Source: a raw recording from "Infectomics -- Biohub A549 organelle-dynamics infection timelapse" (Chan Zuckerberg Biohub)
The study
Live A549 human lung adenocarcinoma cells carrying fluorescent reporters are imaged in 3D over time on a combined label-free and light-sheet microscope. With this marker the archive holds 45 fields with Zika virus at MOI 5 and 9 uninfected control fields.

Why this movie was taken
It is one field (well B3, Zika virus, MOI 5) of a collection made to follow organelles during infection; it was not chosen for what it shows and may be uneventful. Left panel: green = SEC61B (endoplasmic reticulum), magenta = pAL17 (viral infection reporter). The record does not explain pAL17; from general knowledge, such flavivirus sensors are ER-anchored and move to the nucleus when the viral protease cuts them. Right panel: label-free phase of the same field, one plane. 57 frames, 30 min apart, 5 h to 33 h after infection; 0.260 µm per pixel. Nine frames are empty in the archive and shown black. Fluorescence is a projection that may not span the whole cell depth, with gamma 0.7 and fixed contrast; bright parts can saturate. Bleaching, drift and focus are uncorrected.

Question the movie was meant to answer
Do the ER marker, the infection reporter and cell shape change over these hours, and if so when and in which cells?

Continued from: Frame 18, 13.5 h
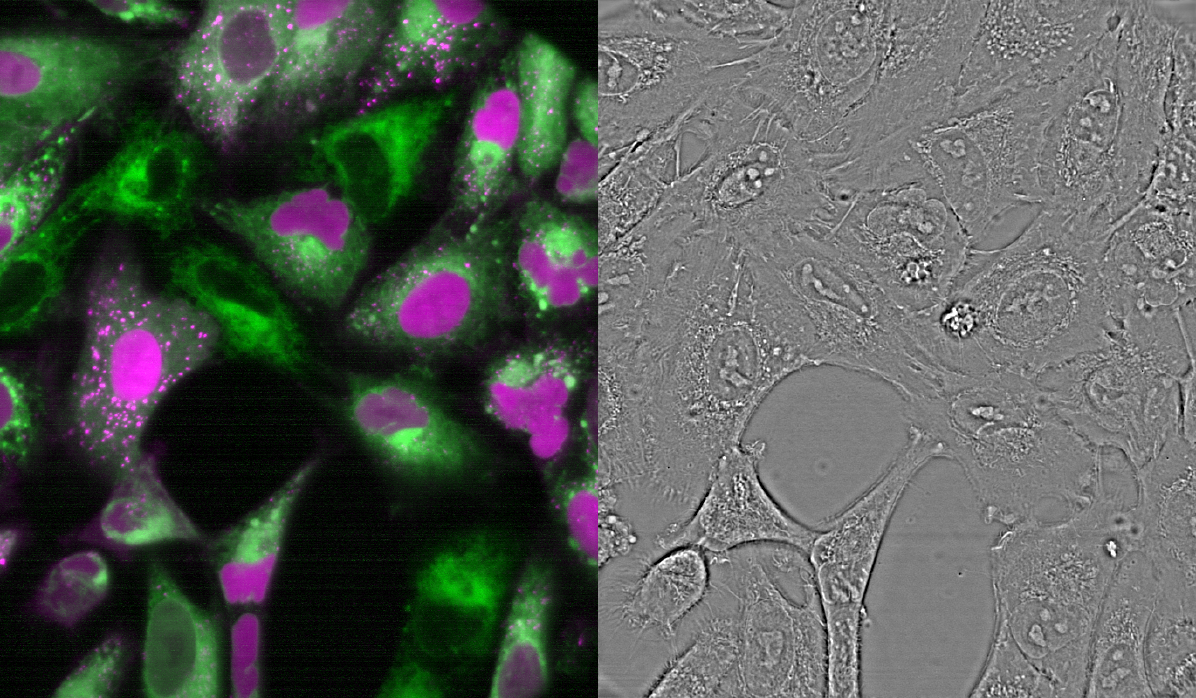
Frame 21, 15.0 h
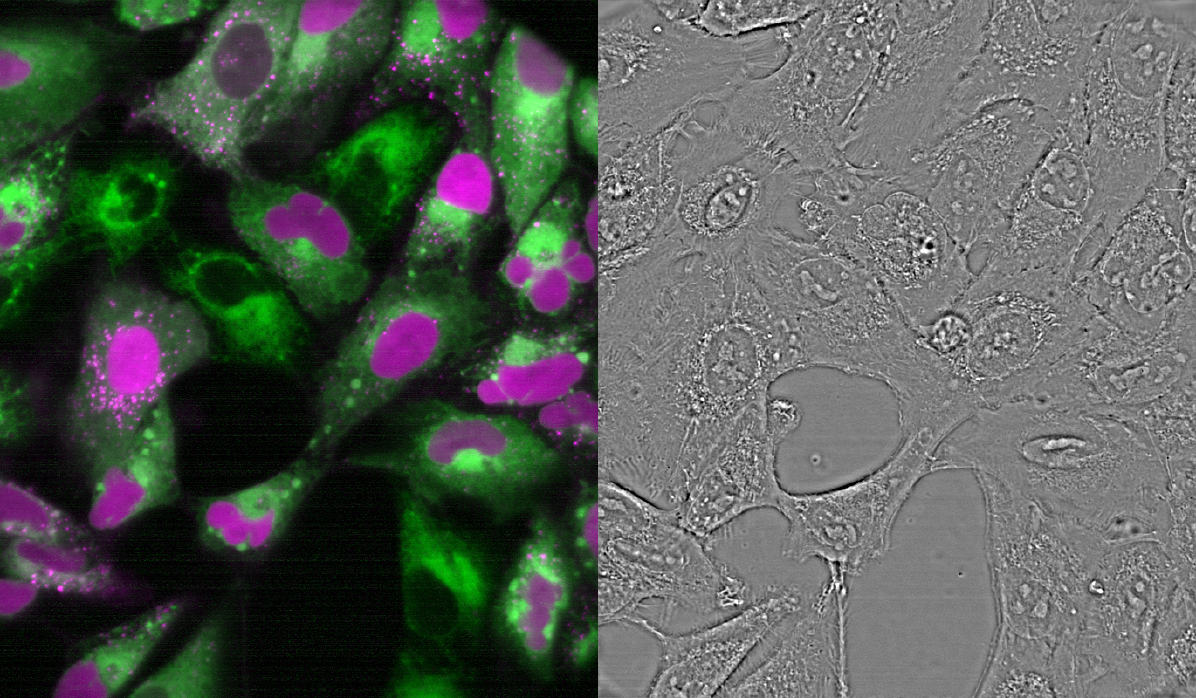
Dense ER is now gathering beside nuclei in several cells. The mixed-reporter cell's SEC61B-rich patch persists while its nucleus bends into a kidney shape around it, and a multilobed cell deepens into petals around a similar patch. The gap-spanning daughter's nucleus lobes against an ER mass with a dark centre. Zika is known to condense most of the ER into one compartment beside a bean-shaped nucleus, organised by microtubules and the centrosome (PMC8699624), so a viral cause is plausible. Nuclear shape alone cannot decide it: uninfected fields also contain lobed and kidney-shaped nuclei with ER in the notch. What differs is the gathering. Here the densest SEC61B has climbed from about 2.8 to 3.7 times the typical cell level since 5 h, whereas in uninfected fields it is about 2.7-2.8 at this time and has not risen.

The third mitotic cell's daughters regained bright nuclear pAL17 by 14.0 h, again consistent with rapid re-import. Puncta in the brightest-puncta cell collected around its nucleus, probably by dynein transport. The gap-spanning daughter pulled away from its sister, leaving a thin tether, as it and the oval-nucleus cell extended toward each other. The SEC61B-rich cells remain nearly pAL17-negative.

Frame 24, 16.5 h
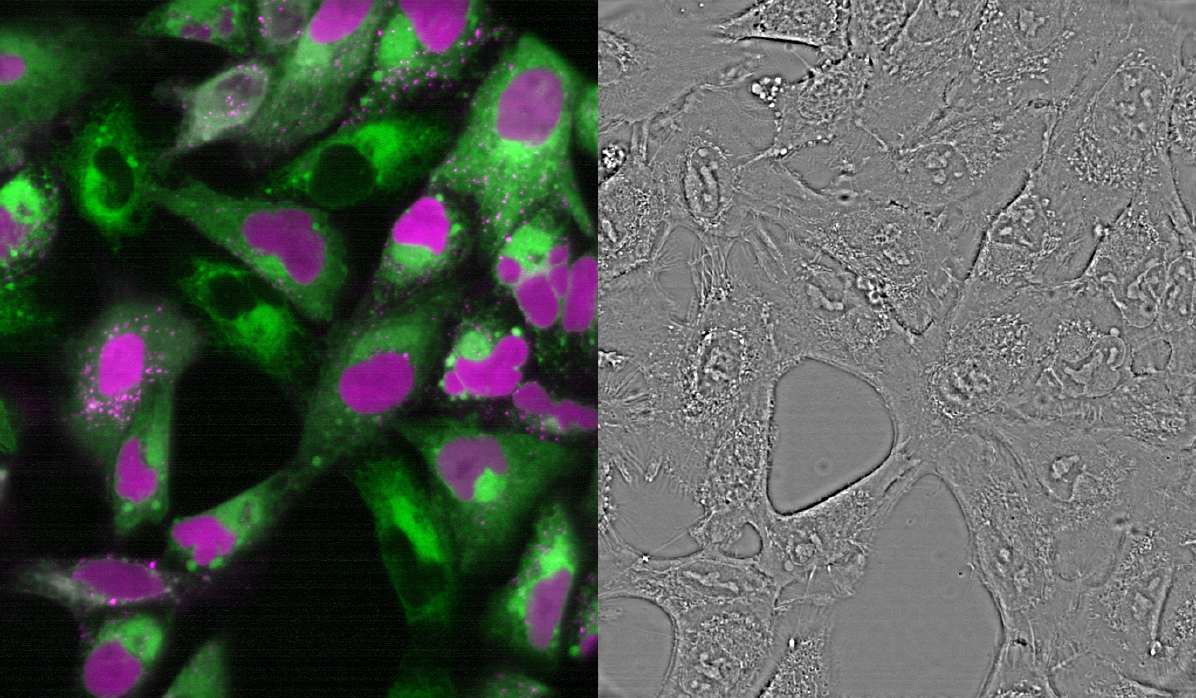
The perinuclear ER is becoming more compact in several cells. In the mixed-reporter cell, SEC61B gathers into a smaller, rounder mass within the nuclear notch. In the upper of the earlier overlapping pair, now multilobed, it becomes almost spherical, still ringed by SEC61B-positive bodies. The bright-nucleus cell, which crept in from the upper right edge, has an ER cap seated against a flattened, then concave, nuclear face. These fit a Zika replication compartment, which in other work forms as ER clusters merge beside the nucleus from about 16 h (PMC10754076). In uninfected fields of the same age the ER stays spread even where nuclei are lobed. The upper SEC61B-rich cell keeps a smooth oval nucleus beside dense ER, so polarised ER alone need not dent it.

Near the upper edge, a cell with mainly cytoplasmic pAL17 rounded by 16.0 h and appears as two smaller cells by 16.5 h, probably division. Their nuclei remain weak in pAL17, so mitosis does not automatically create bright nuclei; their reporter is probably still largely anchored or excluded. Most other pAL17-positive nuclei are now about three times as bright as their cytoplasm.

The gap-spanning daughter released its sister-side tether and lengthened against the oval-nucleus cell, straightening the opening's edge, probably under tension.

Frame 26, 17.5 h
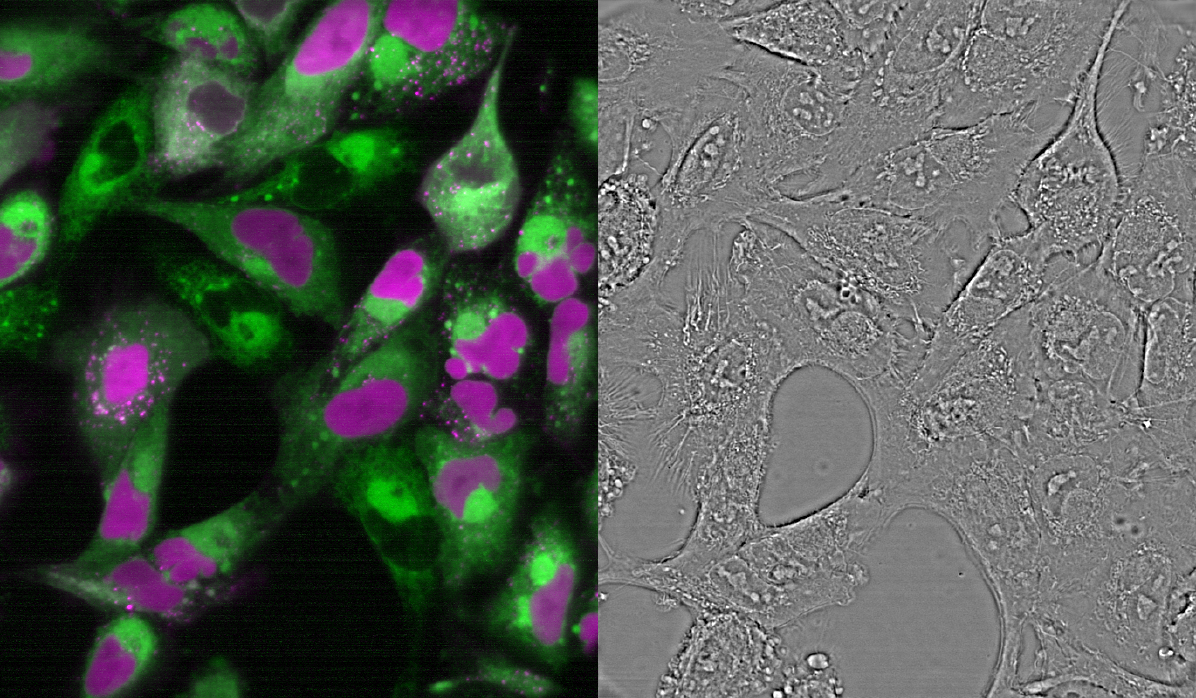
Compact perinuclear ER is now appearing in SEC61B-rich cells too. In the lower one, a diffuse patch became a ring with a dark centre; beside the large gap, an elongated streak condensed into a rounded mass. Their nearly absent pAL17 says nothing about infection, since a cell without sensor cannot report. A ring fits the doughnut-shaped ER compartment that Zika builds around a microtubule-filled core beside the nucleus (PMC8699624). SEC61B-rich cells in uninfected fields keep their ER as an open mesh, which favours a viral cause over ordinary ER crowding at a centrosome. In the mixed-reporter cell, the nucleus now wraps further around its ER mass.

Another cell probably entered mitosis: spread with a bright oval nucleus at 17.0 h, it was a teardrop on a retraction fibre by 17.5 h. Its nuclear pAL17 dispersed, leaving a dark zone that may be condensed chromosomes. It had worn a dense ER cap, so such caps do not prevent rounding.

The small daughter near the upper edge respread with its nucleus still weak in pAL17, supporting a mostly anchored or excluded reporter. Two cells at the sheet's margins contracted and look coarsely granular, with pAL17-positive nuclei intact: possible early cytopathic change, or reversible contraction.

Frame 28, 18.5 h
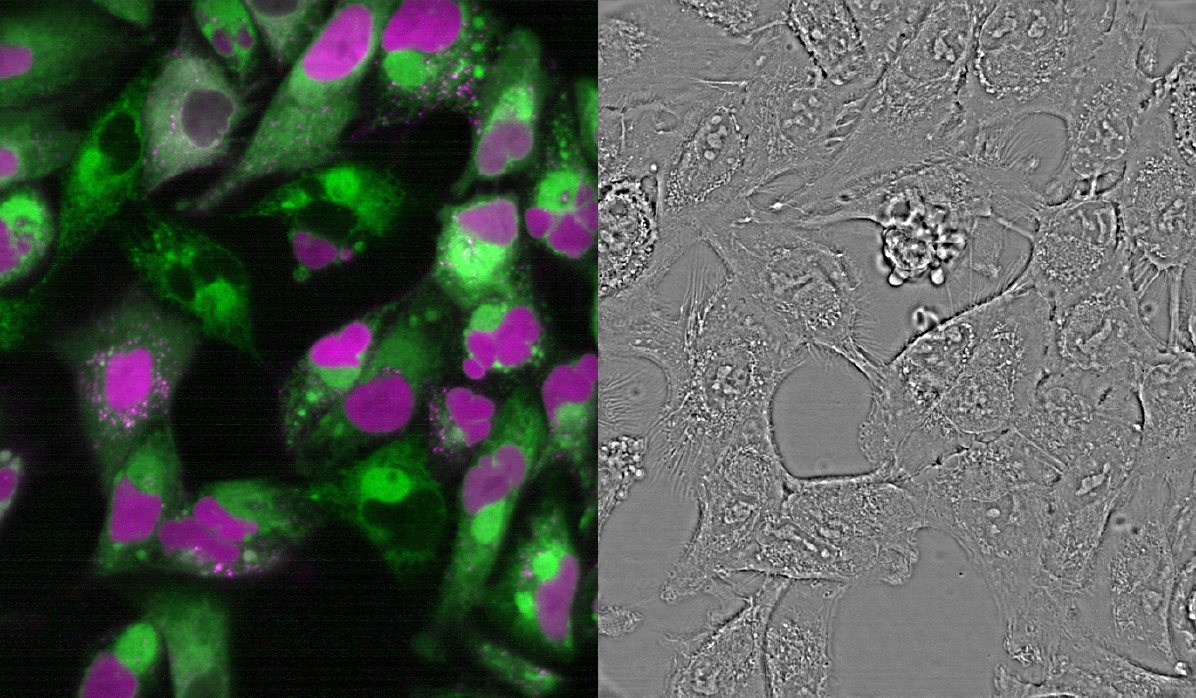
The first clear death in view is probably apoptosis. The upper migrating cell, now spread between the SEC61B-rich cells, had an intact pAL17-positive nucleus at 17.5 h and showed only a newly indented nucleus at 18.0 h. By 18.5 h it had collapsed into a blebbed cluster with a small, angular pAL17-positive remnant, probably a condensed nucleus, trailing retraction fibres and leaving open space. Its SEC61B dimmed sharply, probably because the rounded cell left the projected depth. Its sensor had moved to the nucleus hours earlier, so infection is likely, but its dense ER patch of 12-15 h had loosened before it died; a compact ER mass was not required. Zika could be the trigger, though single dying cells also occur in uninfected fields.

The teardrop divided by 18.0 h, confirming mitosis. Both daughters regained nuclear pAL17 by 18.5 h, again fitting re-import. Their nuclei face each other with dense ER on the outer sides, repeating the sister layout. The ER gathered again within half an hour of division, which suggests that the centrosome places it. That is no rival to a viral compartment, because centrosomes also organise Zika's ring-shaped ER (PMC8699624).

The granular cell at the lower margin apparently respread, so its contraction was reversible; the left-margin cell stays granular.

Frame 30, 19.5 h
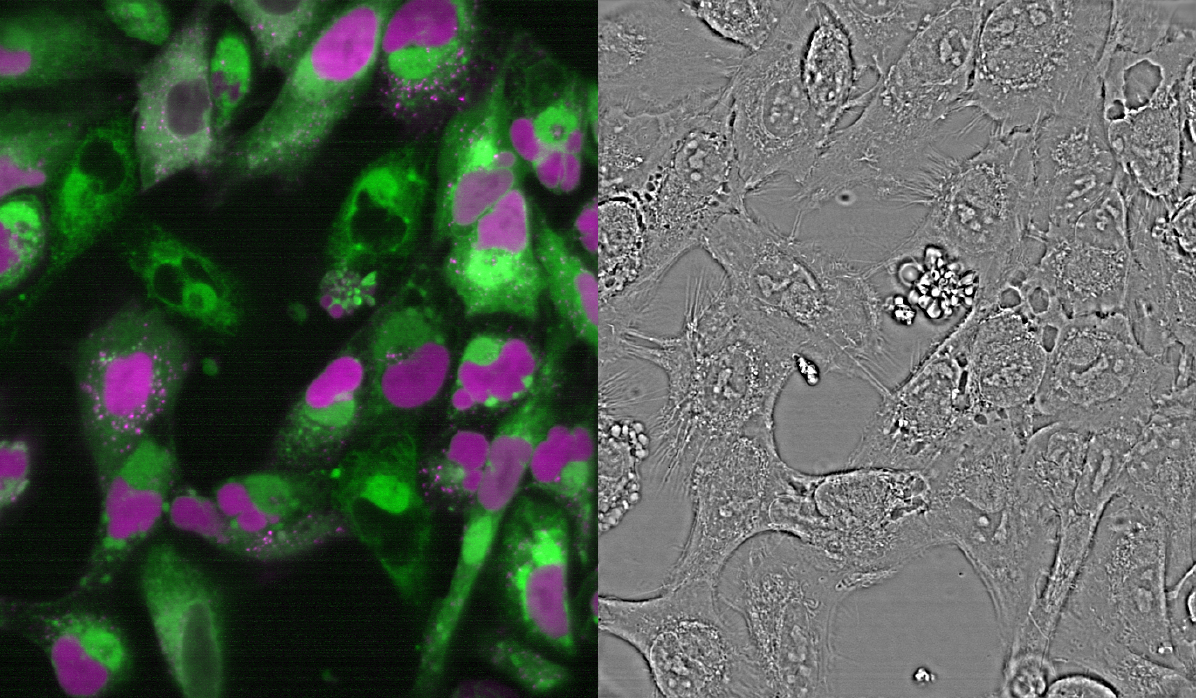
The dying cell is now breaking into apoptotic bodies, which strengthens the reading of apoptosis. Its angular nuclear remnant split by 19.0 h into small pAL17-positive spheres, while separate bodies carried SEC61B, as expected when a blebbing cell parcels nuclear and ER material apart. By 19.5 h the cluster had compacted and a few fragments lay away from it.

Two different cells at the left margin look stressed. The upper, granular one keeps its ER mass, and small clear compartments appear around it by 19.0 h. A lower one, which came into view already blebbing, still carries rounded blebs around a pAL17-positive nucleus; it may be dying, though blebbing alone can be reversible.

The upper SEC61B-rich cell turned and spread fibre-rich edges into the vacated space, keeping its ER mass. The mirror-image pair, probably the recent daughters, pressed nucleus to nucleus as the lower one respread. Multilobed nuclei still crowd around compact ER, one encircling a SEC61B ring, so that arrangement is stable for hours. The SEC61B-rich cells remain nearly pAL17-negative.

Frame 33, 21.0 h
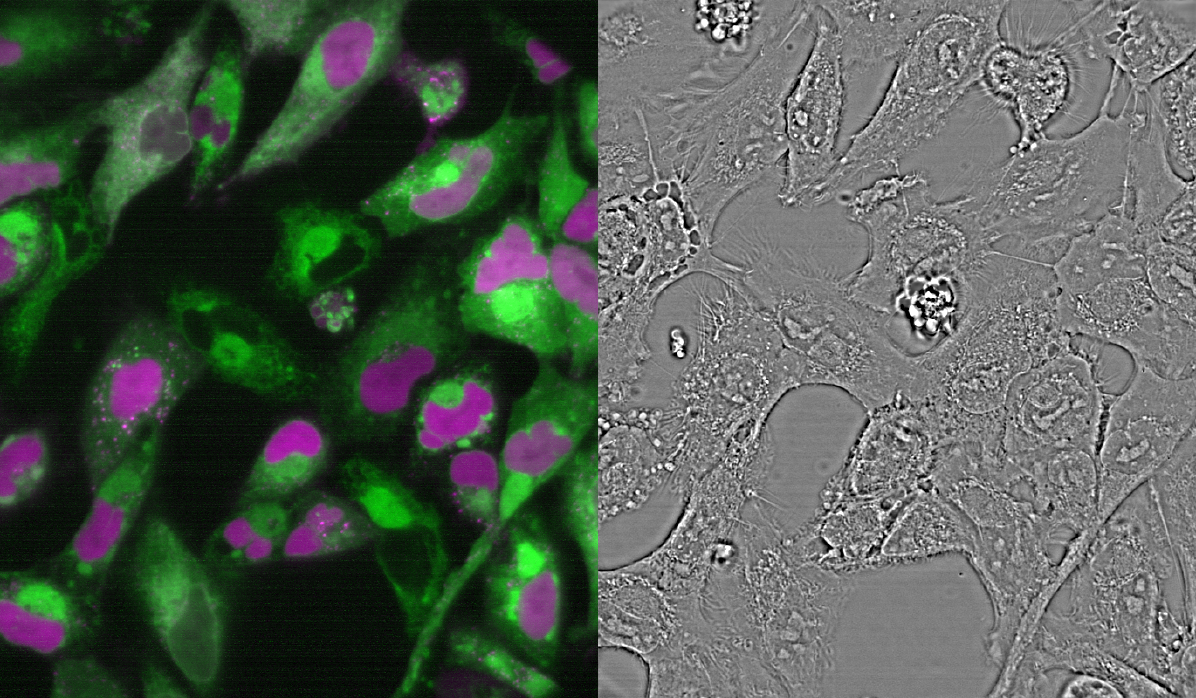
A cell near the upper edge probably entered mitosis. At 19.5 h it had a bright pAL17 nucleus, but by 20.0 h pAL17 filled its still-spread, angular cytoplasm, as when the nuclear envelope breaks down. By 21.0 h it had contracted into a granular body on a stalk, with a compact ER mass still inside. Earlier dividing cells also lost nuclear pAL17 as they contracted; leakage in a dying cell remains the alternative, although no fragments have appeared.

Swelling is a new response. In the SEC61B-rich cell near the left margin, a row of clear vacuoles rims the cell from 20.0 h, and by 21.0 h SEC61B outlines them, so they probably derive from the ER or lie tightly wrapped by it. Zika is known to drive ER-derived vacuolation (PMC6971992). This cell has almost no pAL17, so its sensor cannot say whether it is infected.

The mirror-image pair separated. The upper nucleus curved around its ER mass and the lower became lobed, with SEC61B-positive bodies along its edge. If these are the recent daughters, denting developed within about three hours of division. The blebbing cell at the left margin lost many of its blebs and spread, so blebbing there was not terminal. The SEC61B-rich cells remain nearly pAL17-negative, the lower one still with an ER ring.

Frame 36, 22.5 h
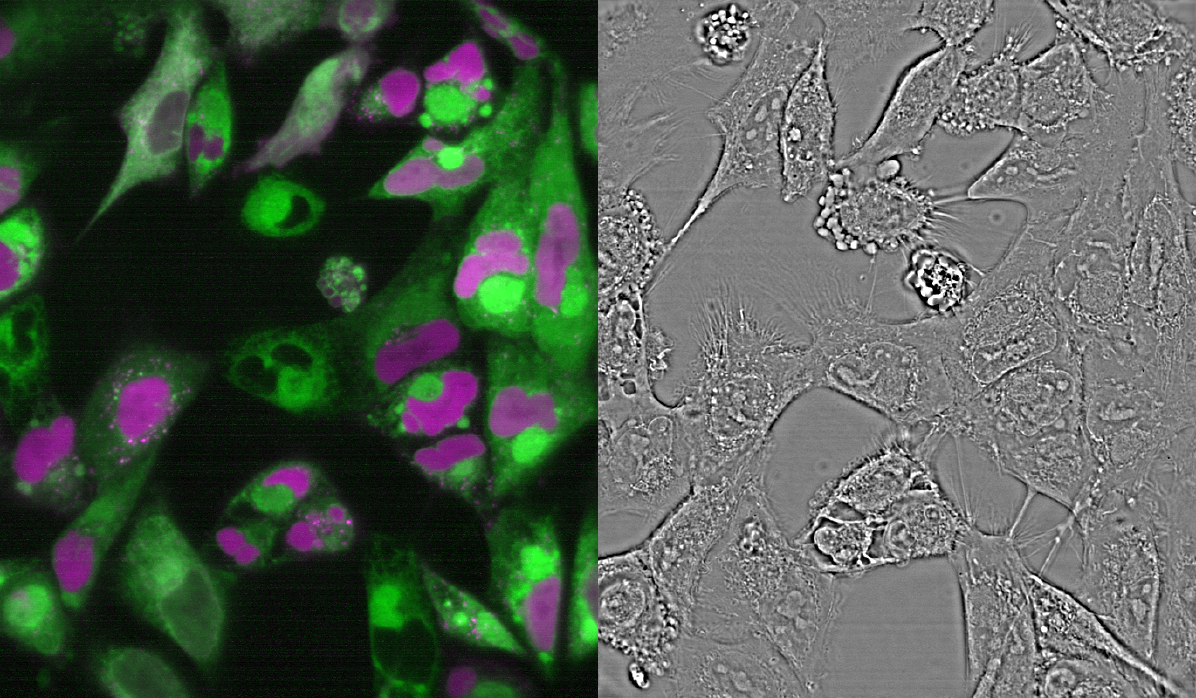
Two cells near the upper edge have divided, one after the other. By 21.5 h two spreading cells occupied the stalked cell's place, both with diffuse cytoplasmic pAL17 that cleared into intact nuclei by 22.0 h, as expected of re-import after mitosis. The right-hand cell holds most of the dense ER and a lobed nucleus, so inheritance may have been unequal. The large cell beside them followed: its bright nuclear pAL17 dispersed by 21.5 h, it rounded into a teardrop on fibres by 22.0 h, and by 22.5 h two elongated cells lie there, their pAL17 still diffuse.

Meanwhile the upper SEC61B-rich cell has retracted onto fibres and grown large blebs. Its compact ER now presses the nucleus into a crescent, so nuclei that long stayed smooth can still be deformed as the ER mass grows denser. With margin cells blebbing too, cytopathic stress is plausible, though blebbing has reversed before. The lower SEC61B-rich cell keeps its ER ring beside a nucleus newly divided by an ER-lined cleft. Both remain nearly pAL17-negative, so this remodelling still proceeds without a readable protease signal.

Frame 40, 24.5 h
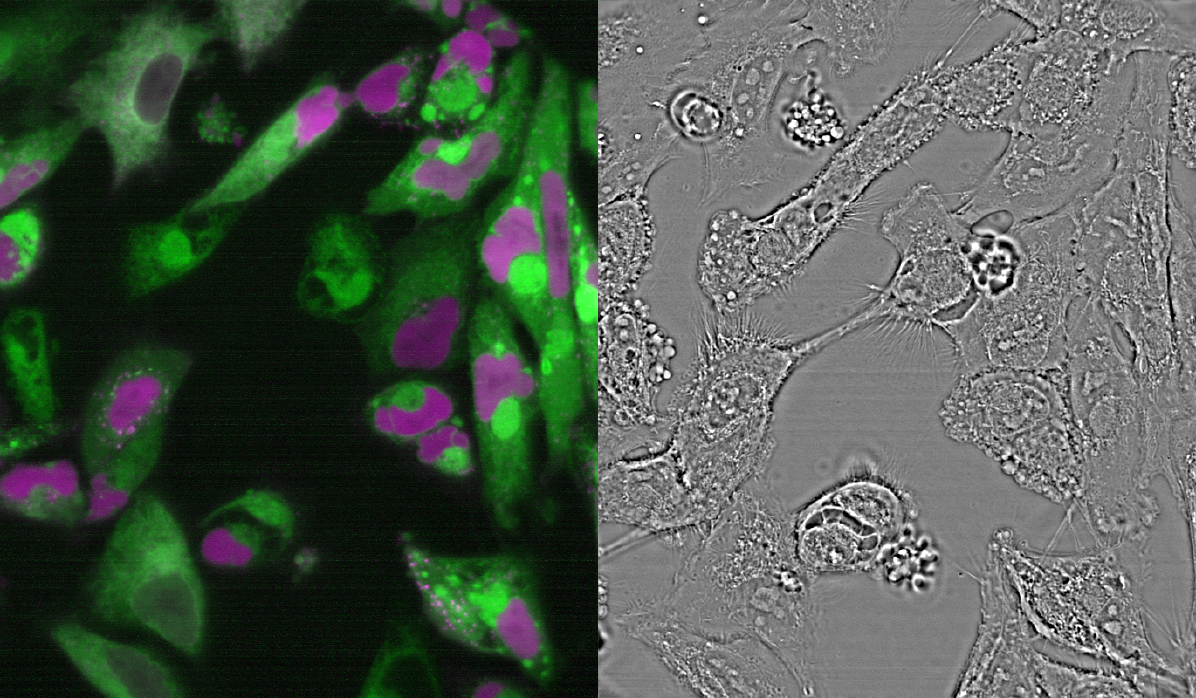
A run of cell deaths stands out, while the clearest pAL17 change is again mitotic. Three cells probably died by apoptosis, fragmenting at staggered times: one at the lower left by 23.0 h, the puncta-rich member of the small cluster (blebbing at 23.0 h, in pieces by 24.0 h), and an ER-bright spindle that shrank before fragmenting by 24.0 h. Virus-induced death is plausible, since sampled uninfected frames show only isolated dying cells, but nothing here reports the trigger.

The elongated cell beside the upper SEC61B-rich cell is a daughter of the large cell that rounded at 22.0 h. Its pAL17, diffuse at 22.5 h, appears in a nucleus at its upper end by 23.0 h and is bright there by 24.5 h, as the cytoplasm loses it. The mother's nucleus was already bright at 21.0 h, so re-import of an already free reporter explains this without new cleavage, though an overlapping neighbour's nucleus complicates the first frames. The large cell nearby, which did not divide, keeps a dark nucleus with about 0.6-0.8 of its cytoplasmic pAL17.

The upper SEC61B-rich cell lost most of its large blebs and elongated by 23.5 h, keeping its ER mass, so its blebbing was not terminal. Both SEC61B-rich cells remain nearly pAL17-negative.

